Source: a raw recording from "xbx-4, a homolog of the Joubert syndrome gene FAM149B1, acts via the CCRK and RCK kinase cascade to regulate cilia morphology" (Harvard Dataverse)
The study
The authors film GFP-tagged XBX-4, the worm homolog of the Joubert syndrome protein FAM149B1, in sensory cilia of live C. elegans, wild type or dyf-18 mutant (DYF-18 is the worm's CCRK kinase). Recordings cover amphid and AWA cilia in the head and phasmid cilia in the tail.

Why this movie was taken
It is one of many raw recordings collected for kymographs and particle velocities. All were deposited, including those the authors filed as not moving or discarded, so movement should not be assumed. This one shows the tail of a dyf-18 mutant, imaged at the phasmid cilia. Grey is XBX-4::GFP, expressed from the xbx-4 promoter (promoter and tag order inferred from the file name); dendrites and tissue autofluorescence may also appear. Single plane, one channel (488 nm), 512 x 512 px at 0.133 µm per pixel, 218 frames 0.301 s apart, 0 to 65.3 s. No stimulus is recorded; age, immobilisation and body orientation are unknown. Lightly smoothed, fixed contrast with gamma 0.5, bright spots may clip, no bleach correction. The stack is inferred to be motion-aligned, so shifting black edges and whole-image jumps or rotations can be artefacts.

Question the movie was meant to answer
Where is XBX-4::GFP in phasmid cilia of a dyf-18 mutant, and do any particles of it move, and if so how fast?

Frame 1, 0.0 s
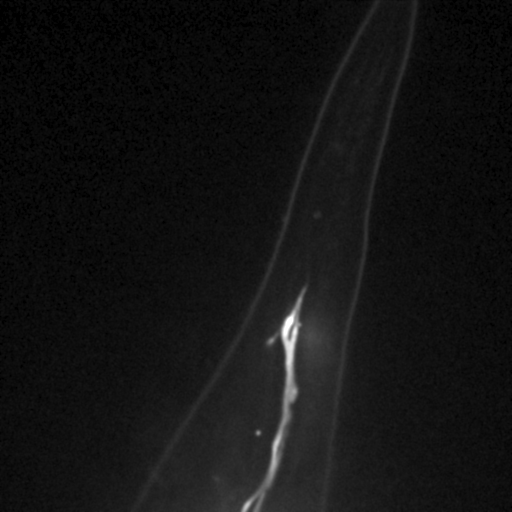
In the worm's tail, the PHA and PHB phasmid neurons on each side send dendrites toward the tail tip, where each ends in a sensory cilium reached by the environment through a glia-lined pore. Cilia are built and maintained by intraflagellar transport (IFT): in wild-type worms, kinesin-2 motors carry trains outward and dynein-2 brings them back, at roughly 0.5 to 1.5 µm/s. CCRK-family kinases such as DYF-18 act with MAK-type kinases (DYF-5 in worms) to control ciliary length and IFT. This recording asks where XBX-4 sits, and whether it travels, without DYF-18.

At the start, XBX-4::GFP fills two closely apposed dendrites, probably PHA and PHB, so it is not confined to cilia. They separate at their endings, where XBX-4 is most concentrated, probably around the ciliary bases and proximal cilia. Beyond, the signal converges and tapers for about 4 to 5 µm toward the tail tip, so XBX-4 probably enters the cilia. A short side process with a swollen end leaves the basal region; it could be a misdirected cilium or a dendritic branch. One dendrite carries a swelling, and an isolated spot lies outside the bundle. The haze beside the endings may be the opposite phasmid out of focus. Transport cannot be judged from one frame.

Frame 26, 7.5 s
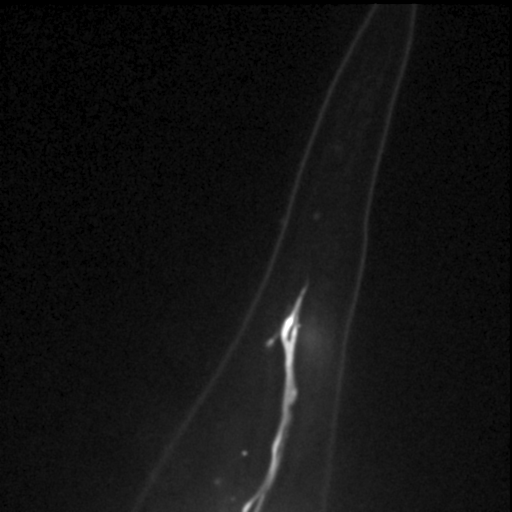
XBX-4 is already moving inside the cilia, outward and slowly. Faint packets brighten the ciliary signal by only a few per cent, so they are hard to see by eye, but along the cilium they trace steady paths. One lies about 3 µm beyond the brighter dendritic ending at 0 s and nears 5 µm by about 6 to 7 s; another goes from about 1.3 to 3.2 µm between 2.7 and 7.5 s. These speeds, 0.25 to 0.4 µm/s, suit slow anterograde IFT: in wild-type phasmid cilia kinesin-II averages about 0.1 to 0.35 µm/s while crossing the transition zone and speeds up beyond it (PMC11043347). The motor is not marked here, so that match is a guess. The dendrites show no comparable directed traffic, and overall XBX-4 stays concentrated at their endings.

The bright spot beside the dendrites is a separate mobile particle. It travels about 3 µm away from the tail tip, averaging roughly 0.4 µm/s, while dendrites and cuticle hold still. It is fastest in the first two seconds, reaching about 0.9 µm/s, halts from about 5 to 6.6 s, then moves again. A vesicle or endosome in another cell is likely, though flow in the body cavity is possible and the spot may be autofluorescent. It lies outside the cilia, so it is not evidence of IFT.

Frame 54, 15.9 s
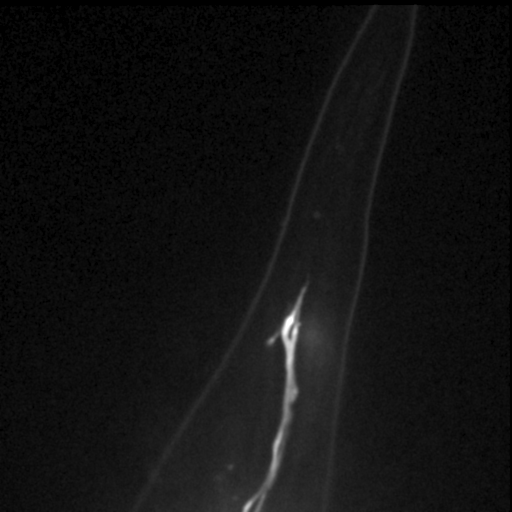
The mobile particle outside the dendrites reverses during this interval, so its travel is not one-way. It moves a little over 1 µm further from the tail tip by 9.0 s, at up to 0.9 µm/s, slows, steps back by about 0.6 µm between 10.2 and 11.4 s, then resumes its original direction, reaching about 0.6 µm/s after 14.4 s. Its net shift is about 2.6 µm, or 0.3 µm/s, while neighbouring dendrites hold still. Back-and-forth steps along roughly one line would suit a vesicle pulled by opposing motors, but confined diffusion or fluid shifts in the body cavity remain possible. Its changing brightness probably reflects movement in depth. It is closing on a faint, blurred spot that has sat further from the tail tip since the start, so at least two compartments share this region.

XBX-4 remains enriched at the dendritic endings without visible redistribution, and the side process and dendritic swelling stay put. Inside the cilia its traffic is fainter than before. The clearest packet creeps from about 5 to 6 µm beyond the ending between 10 and 15 s, roughly 0.2 µm/s outward, but over this interval alone the preferred direction is weak.

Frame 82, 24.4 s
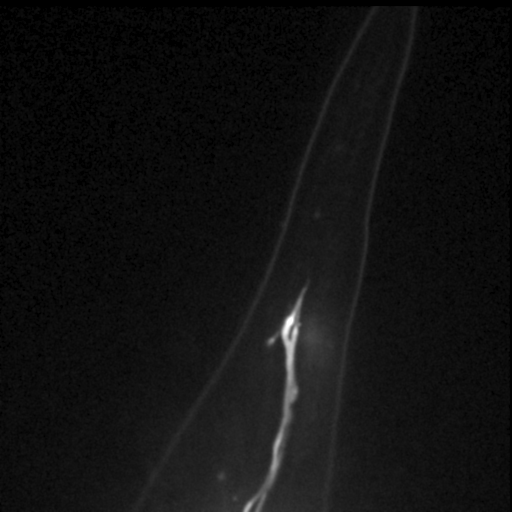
XBX-4 packets again move outward in the cilia. One advances from about 3 to nearly 5 µm beyond the brighter ending by 19.6 s, about 0.4 µm/s, and the interval as a whole favours outward motion at that speed with no matching return. This supports slow anterograde transport in the dyf-18 mutant, while the much larger pool of XBX-4 in the dendrites and their endings keeps its place.

The mobile particle outside the dendrites makes one last run and then stops beside the blurred spot that was already there. Between 15.9 and 17.5 s it shifts about 1.3 µm further from the tail tip, roughly 0.85 µm/s, and settles about 1 µm from its neighbour. The two remain side by side until about 22 s, then draw together by some 0.7 µm and look like a single brighter spot by 24.4 s. A fast run ending near another compartment would suit a vesicle that detaches from its motor, docks or contacts a second vesicle, and fits steady body-cavity flow less well. Overlap in depth could look the same, so fusion cannot be claimed. A third, fainter spot nearer the dendrites holds still throughout.

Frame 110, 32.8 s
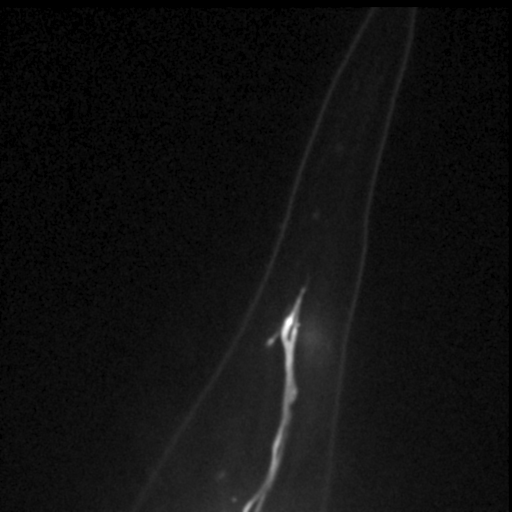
The two compartments outside the dendrites separate again, so the arrest of the mobile particle was not final. From about 26.5 s they are resolved as two spots; one moves toward the dendrites and the tail tip until they are about 1.6 µm apart at 28 s, then they close and are no longer resolved at 32.8 s. An excursion and return beside a nearly fixed neighbour suits two distinct vesicles that had overlapped, one of them tethered, pulled or diffusing in a small space, better than one compartment stretching. The fainter spot nearer the dendrites sharpens after about 30 s, so a small focal change may contribute to their dimming.

XBX-4 holds its overall pattern in the dendrites, their endings and the side process. In the cilia, outward movement is weaker but still present: one packet goes from about 1.1 to 2.1 µm beyond the brighter ending between 27 and 32 s, and another from 3.4 µm at 29.8 s to a little over 4 µm at 32.8 s, about 0.2 to 0.3 µm/s. The small bright point near the end of the ciliary signal at 32.8 s lies where the second packet has arrived. XBX-4 also has a standing local maximum there, so the point is partly a fixed feature with moving material added.

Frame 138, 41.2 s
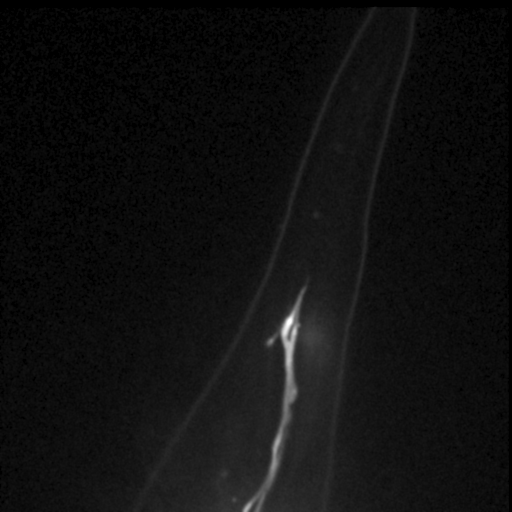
XBX-4 moves outward through the cilia as the clearest packets so far. The one near 4 µm at 32.8 s continues to about 5 µm by 34.6 s and close to 6 µm by 36 s, so the bright point there was partly a passing load and not just a tilt of the cilium. A stronger packet follows, from about 1.7 µm beyond the brighter ending at 36 s to 3.4 µm by 41 s, roughly 0.35 µm/s. Nothing comparable returns. A change of focus would brighten or dim a stretch of cilium at once; a step-by-step advance fits transport better, probably anterograde IFT trains carrying XBX-4, though without a motor or IFT marker that identity is inferred.

The spots outside the dendrites look like one compartment until about 39 s, when its centre appears roughly half a micrometre closer to the dendrites. Because two neighbours had been resolved there, one probably faded or left focus as the other became clearer, so this is not clearly renewed transport. The dendrites, endings, side process and swelling remain unchanged, so the moving packets are a small fraction of a stable XBX-4 pool.

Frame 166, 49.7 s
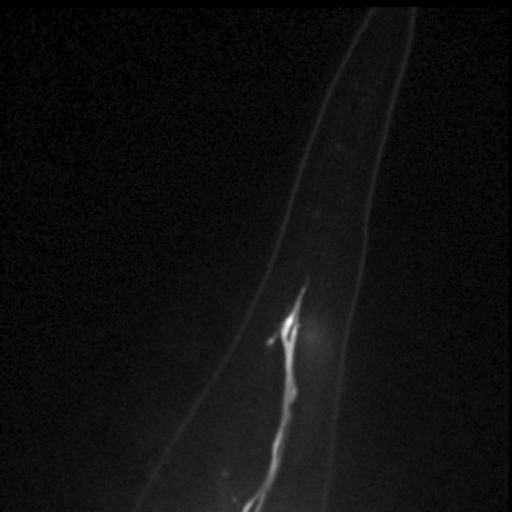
XBX-4 completes its most visible outward trip in the cilia. The packet that was about 3.5 µm beyond the brighter ending at 41 s nearly stalls close to 3.8 µm until about 43.5 s, then advances to 5.7 µm by 47 s at roughly 0.5 µm/s and fades into the distal cilium. Slow progress, a hold and then a faster run would fit a train that changes motors or meets an obstacle: in wild-type cilia kinesin-II hands over to the faster OSM-3 along the way. That handover is a guess here, since neither motor is marked. No equally clear packet returns toward the base, so the return leg may be too fast, faint or dispersed to see. XBX-4 otherwise stays enriched at the dendritic endings, and the dendritic swelling and side process keep their places.

The parked particle outside the dendrites shifts by only about 0.2 to 0.3 µm, and the fainter spot beside it also holds still. That persistence suits a docked or confined vesicle, though its identity remains uncertain. The cilia in this dyf-18 mutant thus combine a stable XBX-4 pattern with continuing outward traffic.

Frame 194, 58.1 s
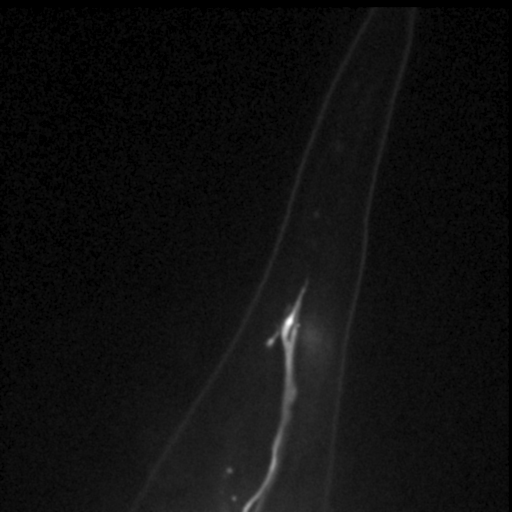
XBX-4 packets keep moving outward in the cilia, less distinctly than before: one goes from about 2.7 to 4.2 µm beyond the brighter ending between 53 and 58 s, about 0.3 µm/s. The same slow speed recurring suggests repeated trains rather than a single event. A small sideways jump of the tissue at 52 to 53 s and a focal change from about 56 s disturb the signal, so this stretch is weaker evidence than the preceding seconds.

The parked particle outside the dendrites probably moves again. It barely shifts until about 54 s, then edges roughly 0.7 µm toward the dendrites and the tail tip by 58.1 s, about 0.2 µm/s and fastest at the end, while the fainter spot beside it stays put. A confined vesicle being pulled or diffusing back toward where it came from would fit. However, most of the shift coincides with the focal change, and two neighbours had been resolved here, so one coming into focus as another fades remains possible. Within about 2 s both spots and the side process brighten while the dendrites, the swelling and the dendritic endings dim by a quarter or more on top of gradual bleaching. A change in focal depth explains this better than loss of XBX-4 from the neurons.

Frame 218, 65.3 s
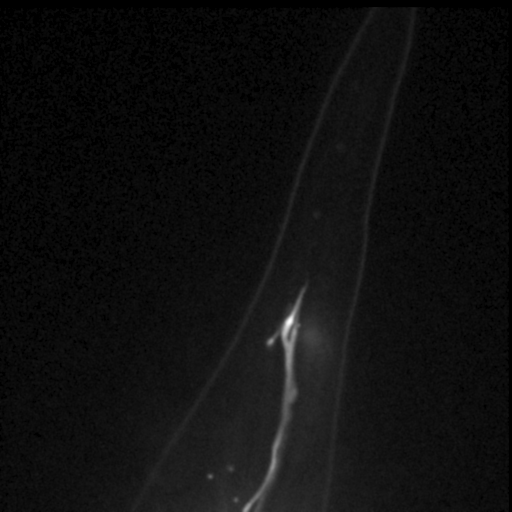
The pair of compartments outside the dendrites comes apart once more. From about 59 s a faint spot lies roughly 1 µm from the parked particle, on the side away from the dendrites; it moves off slowly at first, brightens from about 62 s and is nearly 3 µm away by 65.3 s. Its own path is about 1.7 µm in 6 s, roughly 0.3 µm/s, while the parked particle stays almost in place, then dims and blurs. At 62.6 s it is within about 0.2 µm of where the blurred neighbour lay at the start, so it is probably that neighbour returning to focus as it moves, rather than a newcomer. Several small compartments therefore move, pause and overlap here, and no single track can be assigned to one vesicle throughout.

XBX-4 remains concentrated at the dendritic endings, with a faint distal ciliary taper and an unmoved side process and swelling. In the cilia the signal still drifts outward at about 0.25 µm/s, but no single packet stands out in these last 7 s. Over 65 s in this dyf-18 mutant, XBX-4 thus enters the cilia and part of it moves toward their tips at about 0.3 to 0.4 µm/s, against a large pool that stays put. No return traffic is resolved, which does not show that it is absent.

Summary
PHA and PHB phasmid neurons send dendrites toward the tail tip, each ending in a cilium built and maintained by IFT. In this dyf-18 mutant, XBX-4::GFP fills two apposed dendrites, probably PHA and PHB. It is most concentrated at their endings, probably around the ciliary bases and proximal cilia, and tapers 4 to 5 µm into the converging cilia. This pattern persists from 0 to 65.3 s. The signal falls gradually, as bleaching would produce, and drops abruptly in the dendrites between about 56 and 58 s while neighbouring spots sharpen, so focus explains that step.

Within this stable pattern, faint packets of XBX-4 move outward along the cilia. The clearest goes from about 1.7 µm beyond the brighter ending at 36 s to 5.7 µm at 47 s, with a near stall at 42 to 43 s. The dendrites show no comparable directed traffic.

More conspicuous movement lies outside the dendrites. One particle moves away from the tail tip from 0 to about 17.5 s, with pauses and a short reversal, and stops beside a blurred spot present from the start. The two overlap, separate to 1.6 µm near 28 s, overlap again, and a spot moves away from the parked one after about 59 s.

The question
Location is fairly clear: at 0.0, 15.9, 32.8, 49.7 and 65.3 s, XBX-4 is in the dendrites, enriched at their endings and extending into the cilia. Without a base or axoneme marker, the ciliary boundary is inferred.

XBX-4 also moves. Brightness fluctuations along the cilium travel outward at about 0.3 to 0.4 µm/s, individual packets ranging from about 0.2 to 0.6 µm/s. The outward bias appears in most parts of the recording and is weakest at 7.5 to 15.9 and 24.4 to 32.8 s. No return movement is resolved, but fast or dispersed return would be missed. The two cilia overlap, so neither can be given its own speed. The speed is close to that of kinesin-II crossing the wild-type transition zone, about 0.1 to 0.35 µm/s (PMC11043347), and below the usual speeds further out. In a wild-type recording of the same study, XBX-4 moves both outward at about 0.4 to 0.65 µm/s and back at about 1.1 µm/s. Two other dyf-18 recordings differ from this one: one shows mostly return movement near 0.85 µm/s, the other weak outward movement near 0.2 µm/s. One animal therefore cannot show that losing DYF-18 slows XBX-4. The particle outside the dendrites averages 0.3 to 0.4 µm/s from 0 to 15.9 s, but its location argues against IFT and it may be autofluorescent.

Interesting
1. Outward traffic is slow and the return unseen. Trains driven mainly by kinesin-II, hindered trains, or dispersed return are possible. I am confident in the outward direction, moderately in the speed, and not in the motor. Two-colour imaging with OSM-3, kinesin-II or an IFT protein, across many wild-type and dyf-18 cilia, would test this.

2. A process 2 to 3 µm long with a swollen end leaves the basal region and contains XBX-4 throughout. It could be a misdirected cilium or a dendritic branch. Its presence is certain, its identity is not. One dendritic ending is also at least twice as bright as the other throughout, though depth and overlap could cause this. Axonemal, transition-zone and cell-specific markers in both genotypes would help.

3. Spots outside the dendrites move unevenly, meet and separate while another stays still. Vesicles carried and docked in another cell are possible, as are confined diffusion or drift through focus. I am confident that the first spot moved, but not in its mechanism or cargo. Untagged controls, two-colour spectral imaging, fast z-stacks and endosomal markers would help.

